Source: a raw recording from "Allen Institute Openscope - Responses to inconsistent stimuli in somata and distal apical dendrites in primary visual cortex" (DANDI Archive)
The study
Mice were habituated over days to repeating, consistent visual stimuli; inconsistent events were then introduced during two-photon calcium imaging of primary visual cortex. Each mouse was imaged in one plane: cell bodies or distal apical dendrites of layer 2/3 or layer 5 pyramidal neurons. The study asks how these compartments respond to pattern violations, and whether this changes with experience.

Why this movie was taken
It is one excerpt of many recordings, not chosen for what it shows, and may be uneventful. Awake, head-fixed female mouse 440889 (Cux2-CreERT2;Camk2a-tTA;Ai93, 85 days old) on a running disc, session 2 of 6 deposited. One panel: GCaMP6f fluorescence (brighter when calcium rises with activity) in layer 2/3 cell bodies, 175 µm deep. Squares flow rightward (nasal to temporal) at 50 degrees/s throughout; from 18.7 to 20.7 s, 25% reverse direction. Running was mostly 15-23 cm/s, with 2-s means of 2-10 cm/s between 20 and 28 s; pupil diameter was 0.59-0.69 mm. The clip covers 0-47.47 s in 160 frames, about 0.3 s apart, each averaging 9 raw frames, so faster changes are blurred. Pixels 0.781 µm (field about 387 µm wide); authors' motion correction, light smoothing, fixed contrast, gamma 0.8; orientation may be rotated or mirrored.

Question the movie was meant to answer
Does fluorescence of individual cells change during the clip, which cells and when, and is there any relation to the inconsistent flow or to running?

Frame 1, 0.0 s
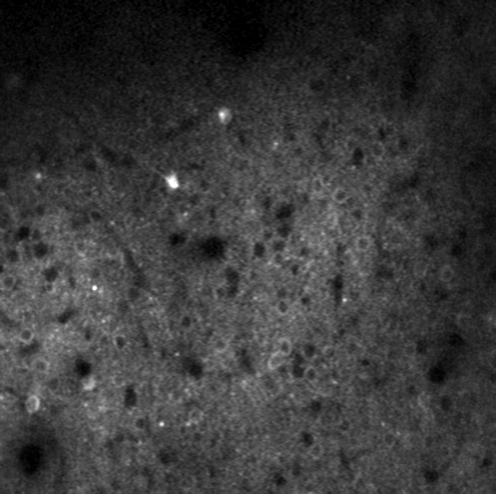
Layer 2/3 pyramidal neurons of awake primary visual cortex are being filmed here. They combine feedforward input about visual motion with feedback and running-related signals, and pass their output to other layers and areas. When they spike, calcium enters through voltage-gated channels and binds GCaMP6f. The indicator's fluorescence rises within roughly a hundred milliseconds and decays over several hundred, so it reports recent firing with a lag. In many models, some of these cells signal mismatch between expected and actual input; reversing a quarter of the flowing squares at 18.7 s tests this, although running also slows soon afterwards.

At the start, during consistent flow and running, most neurons are dim. Several show as faint rings because the indicator fills the cytoplasm but is largely excluded from the nucleus, and a few rings are brighter, notably a neighbouring pair in the lower centre. The haze between them is neuropil, fine dendrites and axons. The dark gaps are probably blood vessels and unlabelled cells, while the dim upper margin may reflect overlying vessels or weaker expression.

One very bright cell with a thin process appears filled throughout. It could be firing strongly, or carry excess indicator or chronically high calcium; a single frame cannot separate these, but a later decay would favour activity.

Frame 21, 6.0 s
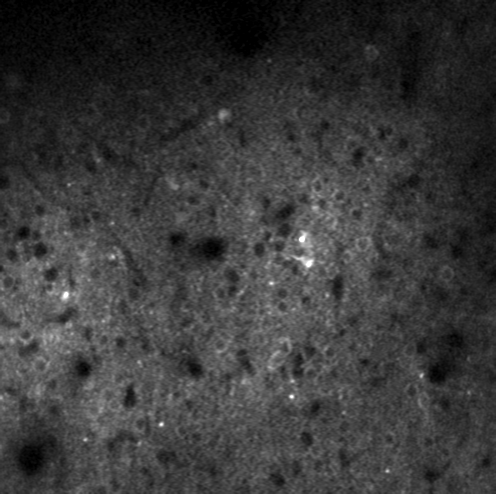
Individual layer 2/3 neurons fire in brief episodes while the flow stays consistent and the mouse runs, so these events cannot reflect the later violation. The very bright cell of the first frame has faded by 0.9 s and relights to over half its first level at 4.8-5.4 s, which argues for repeated activity rather than chronic calcium loading.

The longest event is in a neuron right of centre: its ring flashes at 0.6 s and fades, returns at 2.7 s, saturates with its proximal dendrites at 3.0 s, stays saturated until about 4.2 s, and is a dim ring again by 5.1 s. This probably reflects a spike burst, with back-propagating action potentials opening dendritic calcium channels; the decay includes calcium clearance and GCaMP6f unbinding. A lower-left and a lower-right cell also saturate briefly between 1.2 and 1.8 s. A nearby cell with a short process brightens weakly at 2.1-2.7 s and strongly at 4.8-5.7 s, and is joined by a neighbouring bright spot.

Most other somata stay dim, so firing is sparse. It is not wholly asynchronous: near 5 s the first-frame cell, another lower-left cell, an upper cell and the short-process cell light together, perhaps through shared visual or recurrent input.

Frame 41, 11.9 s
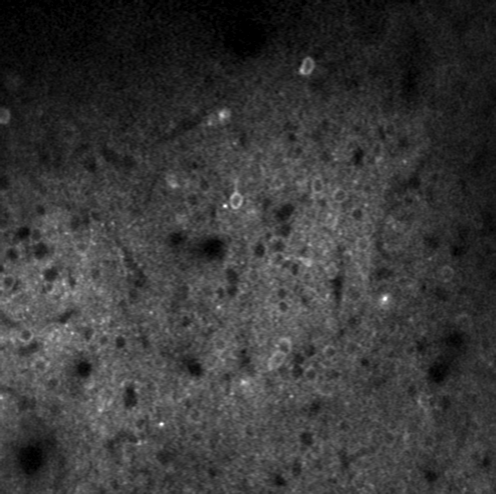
Some layer 2/3 neurons fire in repeated bursts while others join only briefly, still under consistent flow and well before the reversal. A neuron right of centre bursts at 6.6-6.9 s, dims, and saturates with its processes at 7.8-8.1 s. It falls to a faint ring by 9.3 s, brightens again at 9.9-10.2 s and has faded by 11.0 s. The ring returning at 9.9 s shows that its nucleus still largely excludes GCaMP6f, so its solid look at 8.1 s probably reflects display saturation rather than nuclear filling. The short-process cell dims by 8.1 s, flares at 11.0 s and is faint at 11.9 s.

Another soma peaks near 6.9 s, and two rings elsewhere, one with a thin process, appear at 11.9 s. At 9.0-9.3 s the left-of-centre cell that was brightest in the first frame, the upper cell and the lower-left cell light together again, as they did near 5 s, so these cells probably share an input. Most others follow their own schedules, which argues against one running or arousal signal driving all cells in step. Individual squares crossing receptive fields could trigger them, as could recurrent input. Such large bursts mean a single burst during the reversal would be weak evidence of a violation response.

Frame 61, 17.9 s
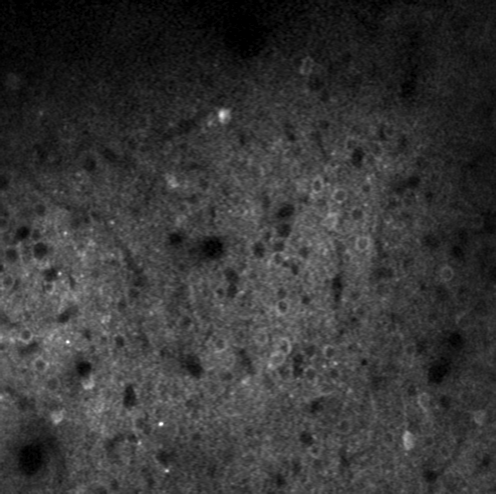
Layer 2/3 neurons keep bursting sparsely under consistent flow, but now a few overlap in time. A neuron right of centre flares as a sharp ring with a thin process at 12.8 s, saturates at 13.1 s as a star of dendrites near lower centre lights, and is mostly decayed by 14.0 s, with a weak return at 17.0 s. The short-process cell brightens from 14.3 s, saturates at 14.9 s, stays bright at 15.8 s and is gone by 17.0 s. Its neighbouring spot brightens with it again, as at 5.1 s, but also lights at 17.0 s when that cell is dark, so it more probably belongs to a separate, often coactive cell than to one of its dendrites.

A cell left of centre and one at lower left jump up together at 14.6 s, as they did near 5 and 9 s, and fluctuate until about 16 s, while an upper cell brightens by 15.8 s and remains lit at 17.9 s. Shared visual or recurrent input could link them; most somata stay dim.

Just before the reversal, the population is fairly quiet, with a moderately bright soma at lower right. This is the baseline for judging the violation, and it already includes loosely clustered bursts.

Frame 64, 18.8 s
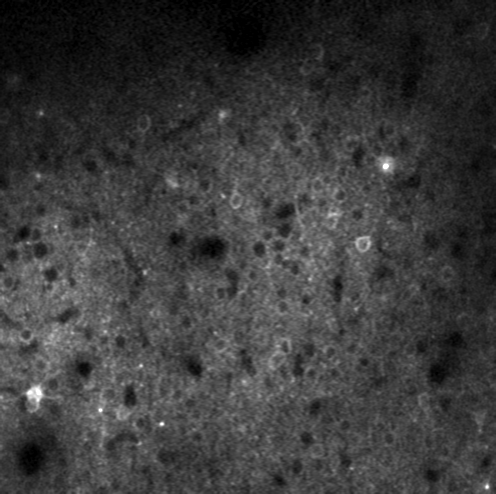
Many layer 2/3 neurons and dendrites become active around the start of the reversal, although at least two begin too early to be responding to it. A compact source at upper right appears at 18.2 s and climbs to its brightest by 18.8 s; its small core and soft halo suggest an apical dendrite seen end-on or the edge of a soma. A neuron right of centre goes from a faint to a sharp ring at 18.5 s and stays bright. Meanwhile, the lower-right soma has faded and the upper cell is dimming.

The field is otherwise unusually quiet at 17.9-18.5 s, with at most two distinct active sources. At 18.8 s there are about nine, against about three in a typical earlier frame. The lower-left neuron, dim at 18.5 s, is saturated with its proximal dendrites, and an adjoining ring, probably a second cell, brightens too; a ring above centre also sharpens. The lower-left cell had burst near 5, 9 and 15 s under consistent flow, so its own burst is not specific.

Each frame averages about 0.3 s, so this one may include enough time after 18.7 s for a visual response. Mean running has not yet slowed, so slowing is an unlikely cause of this step.

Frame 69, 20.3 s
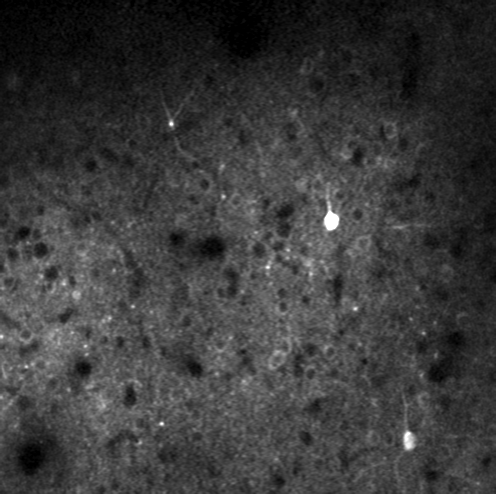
Layer 2/3 activity stays well above its earlier level throughout the reversed flow, with about 6-11 distinct sources per frame against a usual three. At 19.1 s the ring above centre, the neuron right of centre with its process, a lower-centre ring and several dendrites brighten together. Many fade by 19.4-19.7 s, as expected if a few spikes drove GCaMP6f and calcium then cleared, but a branched dendrite right of centre stays lit until about 20.3 s and a lower-left soma peaks at 19.4 s. At lower left, the adjoining ring peaks as its neighbour fades, supporting two separate cells.

A second set follows. A neuron with an upward process, dim in every earlier frame, shows as a ring at 20.0 s and saturates at 20.3 s. The short-process cell, just below it, flashes separately at 20.0 s. A lower-right neuron and a branched dendrite at upper left light abruptly at 20.3 s.

This step starts within a frame of the reversal, late enough for many of its members to be visual responses, perhaps of cells that prefer the reversed direction. The right-of-centre cell was already rising, however, and running slows from about 20 s, which confounds the second set.

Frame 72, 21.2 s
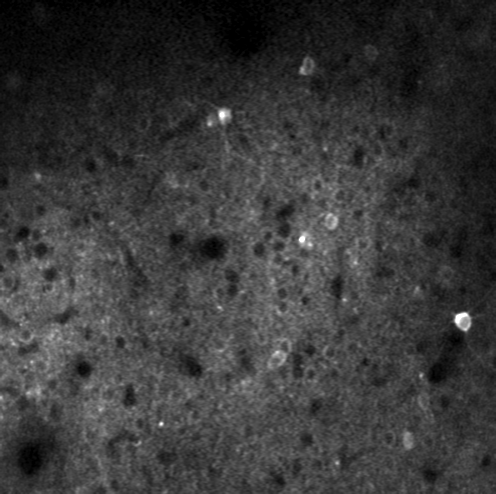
Layer 2/3 activity remains high at the end of the reversal and then subsides as consistent flow returns at 20.7 s, with no further population burst at the switch: about eleven distinct sources at 20.6-20.9 s fall to about six by 21.2 s. The neuron with the upward process and the lower-right cell stay strongly lit at 20.6 s, then fade by 21.2 s, so calcium is probably clearing after their bursts. The former becomes a ring again, as expected for a nucleus that still excludes the indicator.

Near the right edge, a neuron shows as a ring at 20.6 s and saturates with fine processes by 20.9 s. It probably began before the flow was restored, although the 20.6 s frame may straddle that moment; a late response to the reversal, slowing or spontaneous firing remain possible. A top cell and another right-hand ring also appear at 20.6 s, the latter fading quickly.

The upper cell lights abruptly at 21.2 s, late enough to follow the restored flow, but running is slowing and the pupil has begun to widen, so behavioural state is changing too. The spot beside the short-process cell brightens at 21.2 s while that cell is dark, confirming that it belongs to another neuron.

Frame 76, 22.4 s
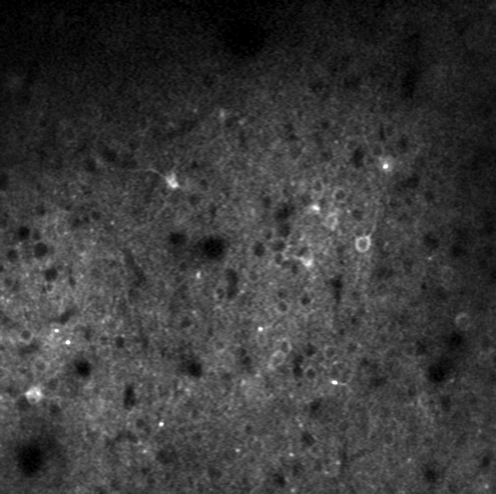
Layer 2/3 neurons keep bursting in turn 0.8-1.7 s after consistent flow returned, even though running has slowed, so sparse firing here does not depend on fast running. The right-edge neuron fades steadily from saturation at 21.2 s to a faint ring at 22.4 s. This smooth decline fits calcium clearance and indicator unbinding with little further spiking.

The short-process cell, a wedge-shaped soma, emerges faintly at 21.5 s, saturates at 21.8 s and then decays, another in its irregular series of bursts. The neuron with the upward process, just above it, brightens as a ring only briefly at 21.8 s, well below its level during the reversal. A cell left of centre rises at 21.5 s, dims by 22.1 s and relights with a long process at 22.4 s, probably after a second burst.

At 22.4 s a right-of-centre ring with its dendrite, the lower-left cell and the upper-right compact source light together, with several puncta, probably dendrites in cross-section. The left-of-centre and lower-left cells are coactive here, as they were before the reversal, so shared input is likely for them, and neither restored flow nor slowing is clearly responsible.

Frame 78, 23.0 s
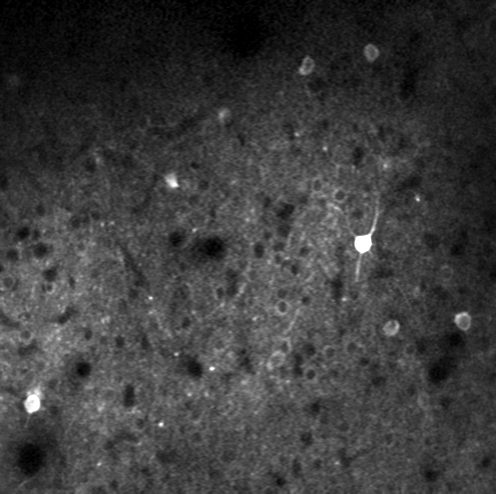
Layer 2/3 neurons now fire in a larger staggered group about 2 s after consistent flow returned, during slower running. The right-of-centre neuron holds a steady ring through 22.7 s, then saturates with three dendrites by 23.0 s. This abrupt step probably reflects a strong spike burst, with back-propagating action potentials raising dendritic calcium. The upper-right compact source fades meanwhile, so it is probably not this neuron's apical dendrite, although a process points toward it.

At lower left, one cell peaks at 22.7 s and fades as the adjoining cell brightens, repeating their earlier sequence; this could reflect local coupling or shared input with different lags. The right-edge neuron rekindles before its earlier signal has fully decayed, and a ring lights nearby at 22.7 s. Two somata also appear in the dim upper margin, so absent expression cannot explain that darkness.

Slowing, delayed effects of restored flow and spontaneous recurrent activity all remain possible drivers.

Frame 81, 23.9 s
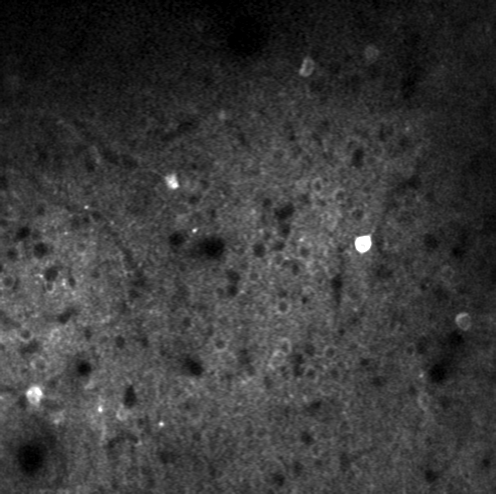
Layer 2/3 neurons are now mostly recovering from the cluster at 23.0 s, while a few fire again, about 3 s after consistent flow returned and with running still slow. The right-of-centre neuron's dendrites stay bright through 23.3 s, fade by 23.6 s and are gone by 23.9 s, yet its soma remains saturated. Thin dendrites probably clear calcium faster because of their high surface-to-volume ratio, though saturation could hide somatic decay.

At lower left, the adjoining cell dims from 23.0 to 23.6 s and its neighbour relights by 23.9 s without it. The pair therefore does not follow a fixed one-way sequence, which weakens the idea that one simply drives the other.

The left-of-centre cell dips at 23.3 s and rebursts with its process at 23.6 s. The right-edge neuron peaks at 23.3 s, then decays, while the ring near it is lost within one frame; many cells here lose half or more of their signal in one 0.3 s frame, so rapid calcium clearance explains this. Such rebursting without any flow change favours ongoing cell-specific drive over a restoration response.

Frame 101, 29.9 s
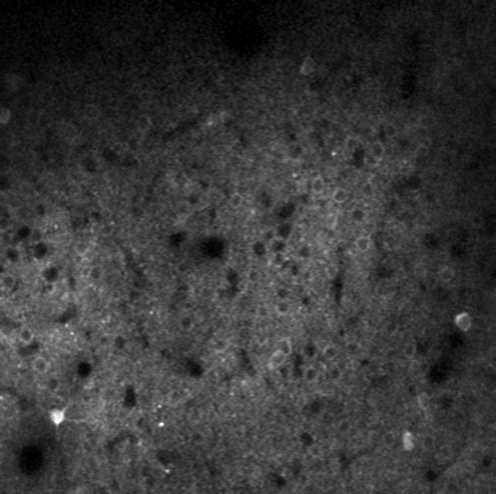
Layer 2/3 activity thins out 4-9 s after consistent flow returned, with a few neurons rebursting rather than new groups being recruited. The right-of-centre neuron falls to a ring by 24.8 s and is faint by 25.4 s, recovers at 26.3 s and more strongly at 27.5-28.4 s, then fades. Its nucleus stays dark at 27.8 s, which supports display saturation, not nuclear filling, at 23.9 s.

A lower-right neuron saturates with a long process from 24.2 to 25.1 s, stays bright to 26.0 s, dims by 26.6 s and saturates again at 26.9 s, probably after separate spike bursts. It and the right-of-centre neuron mostly peak at different times, so they do not follow one common signal.

At lower left, the lower cell of the adjoining pair is modestly lit at 26.0 s without its partner. A third, separate cell lights at 26.6 s and bursts with its dendrites at 29.9 s, just after the right-edge neuron has peaked at 29.6 s and begun to fade. The quiet field at 28.7-29.0 s shows no immediate population surge as running recovers after 28 s, though a delayed effect on the later events remains possible.

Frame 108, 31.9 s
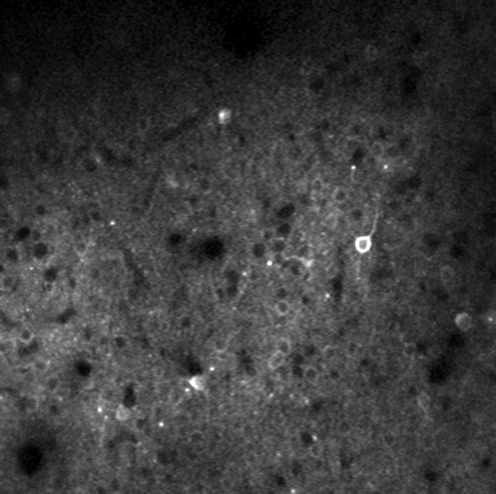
Layer 2/3 neurons build up another staggered group of bursts about 10-11 s after consistent flow returned, so a loose cluster can arise without any violation. The third lower-left cell decays over 29.9-30.5 s, as expected for calcium clearance and GCaMP6f unbinding, leaving the field briefly quiet. A left-of-centre cell then brightens with a thin process at 30.5-30.8 s, dims at 31.0 s and brightens again at 31.3 s, with weaker signals in the lower-left cell that often accompanies it.

The wedge-shaped short-process cell saturates at 31.0 s, dips, partly recovers at 31.6 s and fades, suggesting a second, weaker burst. The right-edge neuron rebursts at 30.8 s and then declines slowly through 31.6 s, more slowly than after its burst near 21 s, so some continued firing is likely there.

The upper cell lights at 31.6 s. By 31.9 s the right-of-centre neuron jumps to a sharp ring with dendrites, probably a strong burst, as a lower cell brightens. Running has dropped again, to about 8 cm/s over 30-32 s, so recovered running cannot explain this build-up; the staggered onsets favour cell-specific drive.

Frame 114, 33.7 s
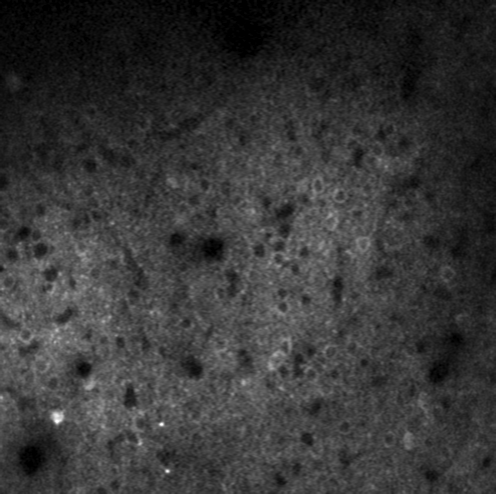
Layer 2/3 neurons wind down from the group of bursts seen at 31.9 s as a few others take over, still under consistent flow. The right-of-centre neuron peaks at 32.2 s, dims at 32.5 s, then sharpens again with its dendrite at 32.8 s before fading to a faint ring by 33.7 s. Passive calcium clearance cannot produce that rebound, so a second spike burst probably did. Its upper-right neighbour, the compact source, brightens at 32.5 s while this ring is dim, further evidence that they are separate cells.

The upper cell decays over 32.2-33.1 s. A cell at lower left brightens at 32.2-32.5 s, the left-of-centre cell peaks at 33.1 s, and the lower-left soma that burst with its dendrites at 29.9 s lights abruptly again at 33.4 s. The lower cell falls to about a third of its signal within one frame, a fast decline but one shared by other cells here, so calcium clearance after a short burst is enough to explain it.

This turnover, 12-13 s after the violation ended, fits ongoing cell-specific drive.

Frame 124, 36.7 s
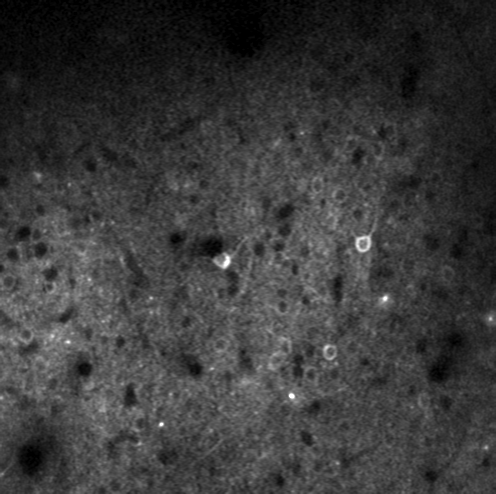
Layer 2/3 neurons fall nearly silent for about 1.5 s, then several start a new group of bursts about 15-16 s after the violation ended. The lower-left soma that was bright at 33.7 s fades over 34.0-34.6 s, with a weak flicker at 34.9 s. Through 35.8 s mostly faint resting rings and brief puncta remain, probably small dendrites or axons crossing the plane, whose own somata may lie outside it.

At 36.1 s the right-of-centre neuron and a wedge-shaped cell beside the large dark vessel near the centre brighten together, and an upper ring lights briefly. This wedge-shaped cell is not the short-process cell, which stays dark. By 36.7 s the first two are strongly lit with their processes, probably after spike bursts, while the upper ring has faded. A lower ring and two compact spots join late.

Shared recurrent or visual input could produce this near-synchrony, but most somata stay dim and chance overlap is possible. With no reported change in flow, a lull followed by a small cluster needs no violation, so a few cells bursting together is weak evidence of mismatch signalling.

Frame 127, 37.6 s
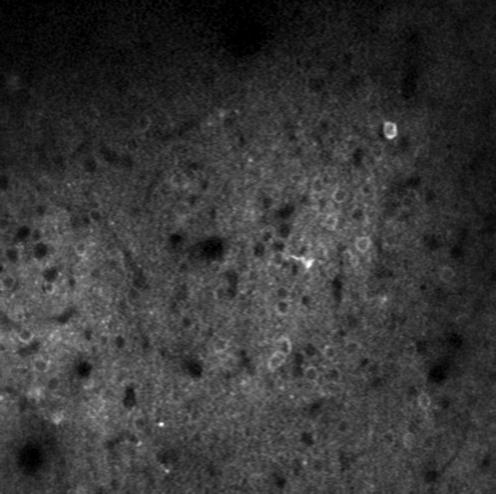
Layer 2/3 neurons hand activity over within about a second, about 16-17 s after the violation ended. The right-of-centre neuron keeps its bright ring and dendrite through 37.0 s, then fades to a faint ring by 37.6 s, as calcium clearance predicts. A compact spot below it fades on the same schedule, so it could be one of its dendrites or a separate coactive cell. The central wedge-shaped cell falls by about half in each successive frame, a rate expected from calcium clearance and GCaMP6f unbinding after a burst.

As these cells fade, an upper-right neuron appears as a ring at 37.0 s, saturates with two processes at 37.3 s and is already dimming at 37.6 s. The short-process cell lights at 37.0 s, dips, then brightens again at 37.6 s, probably from renewed spiking, so it is still bursting well after the violation. The lower-left cell peaks at 37.3 s and fades. This turnover during consistent flow again shows that staggered recruitment needs no violation.

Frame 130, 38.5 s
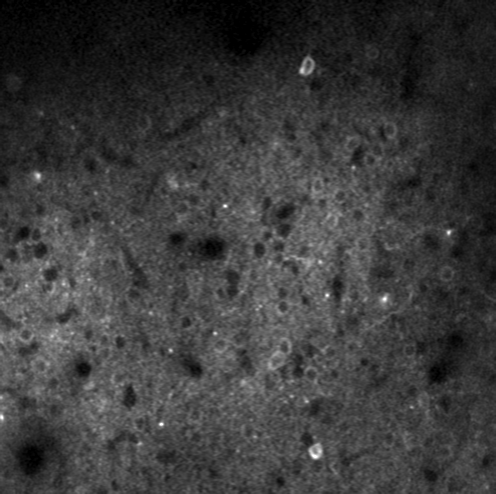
Layer 2/3 neurons keep passing activity between single cells and small processes, about 17-18 s after the violation ended. The upper-right neuron fades to a faint ring over 37.6-38.2 s, as calcium clearance predicts. The short-process cell falls from its 37.6 s peak almost to baseline by 37.9 s, and its process is faintly visible again at 38.5 s as its signal starts to recover, so a weak new burst is more likely than a lingering dendritic signal.

A lower-right neuron with a thin process and a left-of-centre cell flare together at 37.9 s, then fade. A lower cell follows at 38.2 s and stays bright, while a top cell sharpens from faint to bright ring by 38.5 s.

Puncta flash in a lower group at 38.2 s and elsewhere at 38.5 s, probably dendrites or axonal boutons of cells outside the plane. The compact spot below the right-of-centre neuron rebrightens while that ring stays faint, favouring a separate cell.

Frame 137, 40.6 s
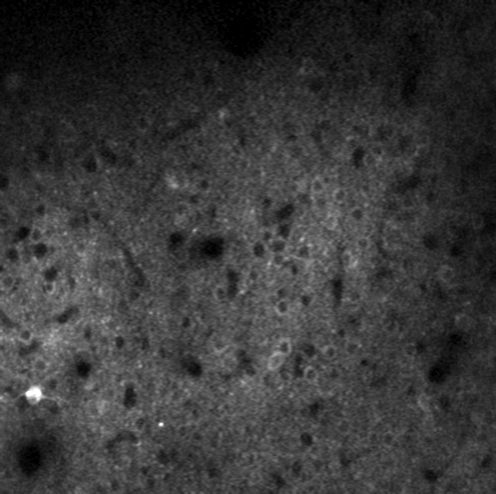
Layer 2/3 neurons drift into another lull, and then one fires strongly, about 20 s after the violation ended. The top cell keeps a bright ring through 39.1 s and fades by 40.0 s, probably after a short run of spikes. The lower cell drops to a faint ring in one frame, a steep fall like several others in this field that calcium clearance can explain.

Paired puncta at left flare at 39.1-39.4 s without a visible soma, probably dendrites or boutons active together. A ring beside the lower-centre pair lights at 39.4-39.7 s and is dim by 40.0 s, the left-of-centre cell brightens at 40.0 s, and another ring at left is lit at 40.3 s. One lower punctum stays bright throughout, so it more likely reflects stable fluorescence than spiking.

By 40.6 s the lower-left neuron, at most hazy at 40.3 s, saturates with fine processes on both sides, probably from a strong burst whose action potentials spread into its dendrites. Under unchanged flow, with most somata dim, this favours cell-specific drive.

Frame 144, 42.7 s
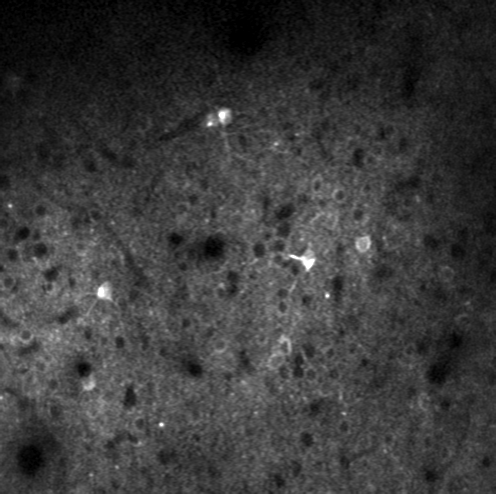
Layer 2/3 neurons mount another staggered group of bursts 20-22 s after the violation ended, led by the right-of-centre neuron. It goes from a ring at 40.9 s to saturation with three dendrites at 41.2 s, probably a strong burst with action potentials invading its dendrites. The dendrites fade first while the soma stays saturated through 42.1 s, and the ring returns at 42.4 s and dims by 42.7 s. This again fits slower somatic clearance and a nucleus that excludes GCaMP6f.

At lower left, a cell above the one that burst at 40.6 s brightens as it fades. A star of dendrites near lower centre lights at 41.2 s and decays until 41.8 s. It lit with this same right-of-centre neuron at 13.1 s, so it is probably a real, recurring calcium event in a cell just outside the plane.

A left cell lights at 41.8 s, the upper cell at 42.1 s, and both persist. One of the lower-centre pair peaks at 42.4 s, then the short-process cell saturates at 42.7 s after a weaker flash at 42.1 s. Such staggered recruitment under unchanged flow needs no violation.

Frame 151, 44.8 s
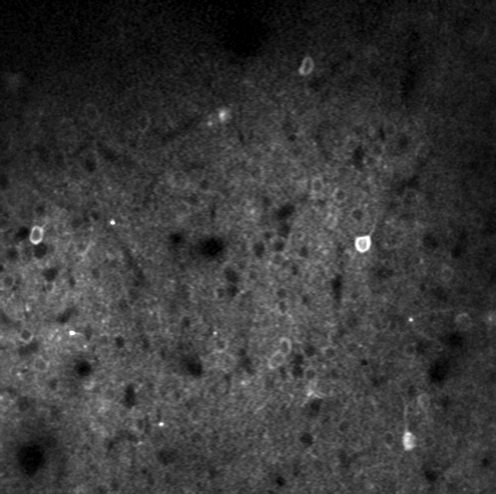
Layer 2/3 neurons keep rebursting individually 22-24 s after the violation ended. The right-of-centre neuron jumps from a ring at 43.0 s to saturation with dendrites at 43.3 s, falls back to a moderate ring by 44.2 s, then saturates with dendrites again at 44.5 s. Two spike bursts about 1.2 s apart probably explain this, the second adding calcium before the first had fully cleared.

The short-process cell instead fades steadily over 43.0-43.6 s and is lost by 44.2 s, a smooth decay that fits calcium clearance. The upper cell dims by 43.3 s and rekindles strongly at 44.5 s.

A left-edge neuron lights with a thin process by 44.2 s and is dimming at 44.8 s. Two rings take turns in the dim upper margin, and a lower-right neuron with its process appears abruptly at 44.8 s. These differing schedules under unchanged flow again favour cell-specific drive, though individual squares crossing receptive fields could contribute.

